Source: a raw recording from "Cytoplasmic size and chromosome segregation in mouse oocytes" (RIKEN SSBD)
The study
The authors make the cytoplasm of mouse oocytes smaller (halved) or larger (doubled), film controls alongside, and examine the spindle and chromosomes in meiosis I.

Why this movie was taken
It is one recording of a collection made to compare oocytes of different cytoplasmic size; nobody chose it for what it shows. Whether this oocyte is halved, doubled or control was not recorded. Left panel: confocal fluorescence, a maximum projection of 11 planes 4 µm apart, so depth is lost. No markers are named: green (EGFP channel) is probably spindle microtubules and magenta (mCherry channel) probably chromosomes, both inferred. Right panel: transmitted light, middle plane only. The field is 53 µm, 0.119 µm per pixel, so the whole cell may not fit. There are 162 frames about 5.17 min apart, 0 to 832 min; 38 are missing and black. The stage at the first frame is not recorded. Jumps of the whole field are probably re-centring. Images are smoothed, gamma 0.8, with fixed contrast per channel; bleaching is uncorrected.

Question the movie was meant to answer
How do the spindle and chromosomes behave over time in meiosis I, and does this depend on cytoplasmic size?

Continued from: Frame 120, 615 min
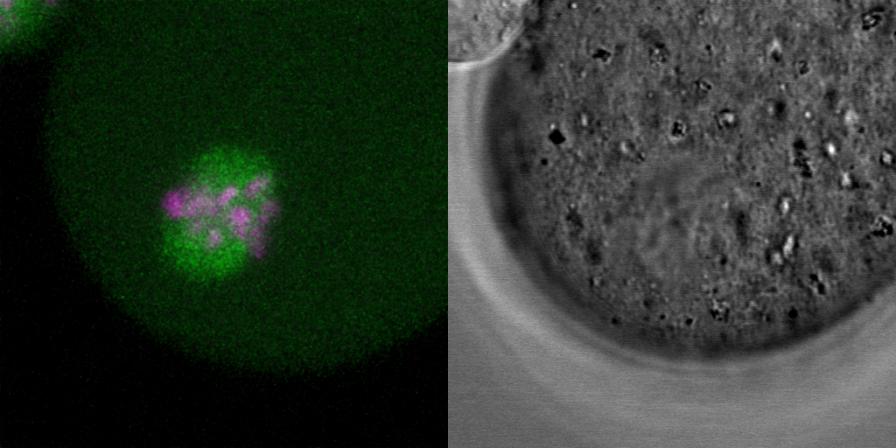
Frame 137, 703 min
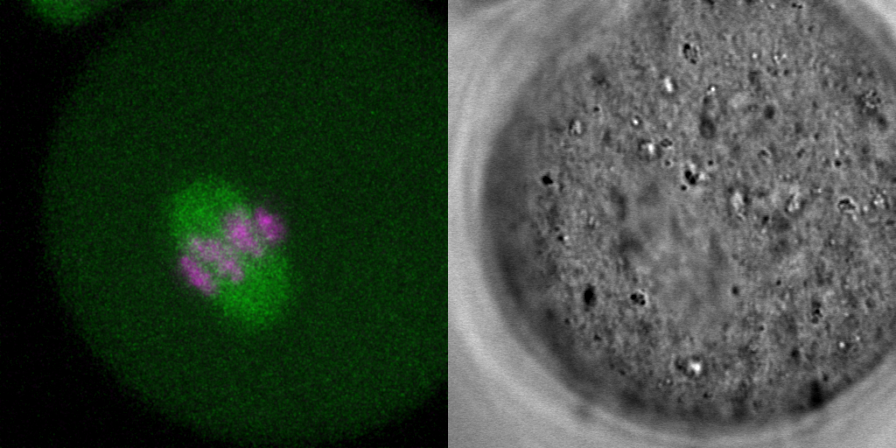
The oocyte has elongated its meiosis II spindle and gathered its chromosomes into a plate across its middle, a late prometaphase or metaphase II-like state. Bipolarity holds throughout, with probable microtubules at both poles: the spindle goes from about 17 to 19 µm long, mostly by 677 min, and is roughly 19 by 11 µm at 703 min. Congression follows unevenly. A belt already present at 625 min loosens again, and at 630–636 min the chromosomes spread 11 µm or more along the axis as loose arcs; the belt then narrows by 661 min and stays narrow to 703 min, with bodies drawn out roughly along the axis and the plate nearly perpendicular to it. Opposing pulls on sister kinetochores probably do this.

Chromosomes at the plate edges protrude beyond the spindle's flanks. There is no anaphase; mouse eggs normally arrest here because Emi2 restrains the APC/C.

The spindle turns about 60° overall, with much rocking on the way, and lies roughly 20 µm from the nearest visible cortex, against 15–16 µm. Rolling could cause both, so true inward movement is unproven.

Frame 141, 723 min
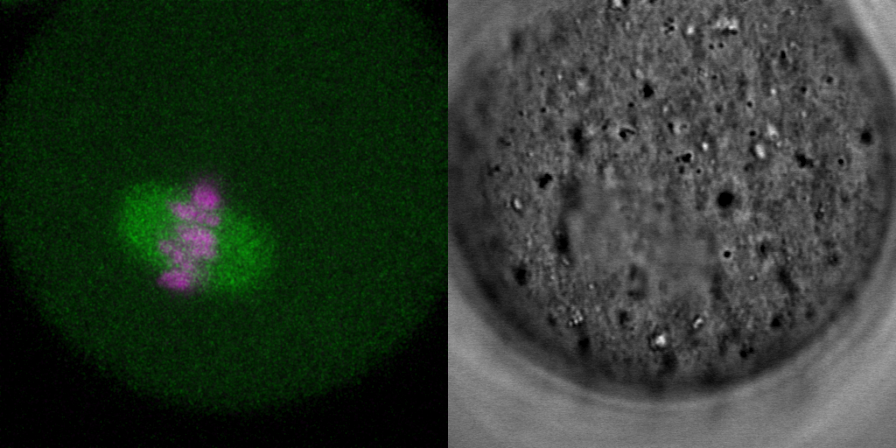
The oocyte holds a metaphase II-like state, its chromosomes staying at the middle of a stable bipolar spindle that swings round as one unit. The spindle stays about 19–20 by 10–11 µm, while its axis turns roughly 35° in projection, mostly after 708 min. The plate turns with it, keeping within about 10° of perpendicular to the axis, so probable microtubule attachments keep it centred.

The chromosomes look splayed and irregular at 708 min, then form a band about 6 µm deep and 14 µm across at 723 min. Small bodies still protrude at its edges, so minor adjustments continue. No sister separation occurs, consistent with the usual metaphase II arrest.

The spindle's centre remains about 19–20 µm from the nearest visible cortex, so it has not migrated. Cytoplasmic forces or rolling of the whole oocyte could turn it; the polar body leaves the field, removing the best landmark.

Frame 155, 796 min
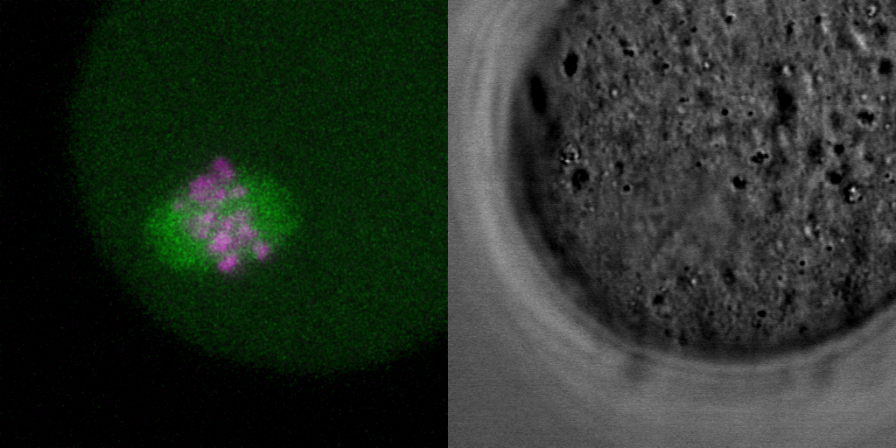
The oocyte keeps its chromosomes in a metaphase II-like state while the whole spindle swings one way and then partly back. The axis turns roughly 85° in projection between 723 and 760 min, then reverses by about 50° by 796 min, with some wavering. The reversal argues against steady one-way rolling; shifting cytoplasmic forces or irregular rolling could both explain it. The spindle stays about 18–20 by 11–12 µm and the plate turns with it, staying close to perpendicular, so microtubule attachments probably hold.

The chromosomes splay into separate bodies at 749 min, tighten by about 770–775 min, and spread deeper along the axis again at 796 min. Because this comes and goes without two sets parting, tilt and small attachment movements are likelier than sister separation. More than 90 min in this state supports metaphase II arrest.

The spindle's centre now lies about 13–14 µm from the nearest visible cortex, against 19 µm, mostly approaching after 760 min. Since this resembles its distance near 615 min, an off-centre spindle viewed from changing angles could explain both values; true migration remains unproven.

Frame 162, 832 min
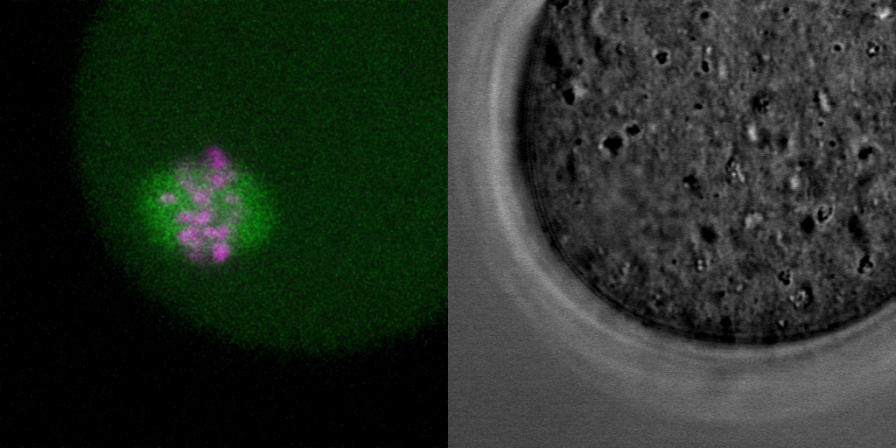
The oocyte ends the recording still in a metaphase II-like state, with a bipolar spindle and no sister separation, which extends the probable arrest beyond two hours. Its chromosomes form a loose belt about 13–14 µm across, with distinguishable bodies. One body sits apart toward one pole, 4–5 µm from the spindle's centre, and a second lies about 3 µm out on the other side; a similar pair is already present at 806 min. They may be poorly aligned chromosomes, but bodies on both sides of the belt fit the near and far rims of a tilted plate better.

The spindle appears shorter, from about 18 to 16 µm, while its width stays near 11 µm. A tilt of about 30° would suffice, so microtubule loss is not required. Its axis rocks by roughly 20° without a sustained turn, and its centre comes to about 11 µm from the nearest visible cortex, against 13–14 µm. Continued rolling could explain both this and the apparent shortening; active migration remains unproven.

This one oocyte, whose treatment is unknown, cannot test the effect of cytoplasmic size.

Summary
The oocyte uses microtubules, without centrosomes, to align and divide its chromosomes, then repeats spindle assembly without reforming a nucleus. Markers are inferred. Its nuclear envelope is gone by the second frame (5 min, unless recording paused), and the chromosomes gather by 21 min. Probable microtubules form a ball by 47–67 min, pushing bivalents to its surface, then a bipolar barrel by 124 min. Bivalents form a belt at 150 min with stragglers near both poles, and a tighter but still shifting plate from about 300 min. The spindle is nearly central until 186 min, then moves steadily off-centre, from about 24 to 17 µm from the nearest cortex by 388 min and 12 µm by 475 min, unless rolling contributes. Anaphase I starts between 475 and 486 min, probably after separase cuts arm cohesin, in a spindle lying nearly parallel to the surface, which swings upright as the polar body bulges out. The chromosome sets reach about 26 µm apart by 506 min, and the midzone pinches to a neck under 2 µm by 558 min. New microtubules appear by 574 min, a second bipolar spindle by 610 min, and a metaphase II-like state from about 703 min holds until 832 min, consistent with arrest.

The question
Partly. The movie shows meiosis I behaviour well: a microtubule ball (67 min) becomes bipolar (124 min) before bivalents align (150–377 min), the plate loosens again (388 min), the spindle moves off-centre (from about 186 min), and the sets separate (486–506 min) with a small body lagging between them. Anaphase follows envelope breakdown by roughly 8 h. Kinetochores are not visible, projection hides depth, and missing frames blur exact timing.

It does not answer whether cytoplasmic size matters. The outline is about 58 µm across (0 min), compatible with halving, but the treatment is unrecorded. In three other oocytes of the set, one about 60 µm across also divides (near 425 min), while one of about 66 µm and a larger one that starts with two nuclei are still undivided near 1000 min. That is suggestive only; matched halved, doubled and control oocytes are required.

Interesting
1. A small chromatin body lags between the sets at 486–491 min, although the plate had been tight at 377 min. It then trails the outer set and merges with it by 537 min, so it probably ends in the polar body. That it lagged is fairly sure, its destination moderately; whether it belonged there is unknown. It could reflect a merotelic attachment or a prematurely separated chromatid. Kinetochore labelling, faster imaging and chromosome counts in the egg would test this.

2. The second spindle goes from first new microtubules to a belt in about 35–50 min, against about 140 min in meiosis I, and stays smaller (about 19 by 11 against 22 by 15 µm). Inherited tubulin and organizing centres, or spindle factors that rise by meiosis II such as TPX2 and Prc1 (PMC2556383, PMC7253481), might speed assembly; fewer chromosomes or lost material might limit size. Size is fairly sure, speed moderately. Tracking organizing centres in 3D, or removing cytoplasm after anaphase I, would test it.

3. The first spindle enters anaphase nearly parallel to the cortex and turns upright only while the sets part (about 75° off the surface normal at 475 min, 35° at 491 min, 5° at 517 min). Actin assembled at anaphase onset, which in other mouse oocytes drives the spindle into the cortex (PMC6168559), might capture one end; projection could exaggerate the angles. The turn is fairly sure, its cause is not. Imaging actin in 3D through anaphase, then inhibiting formins, would test it.

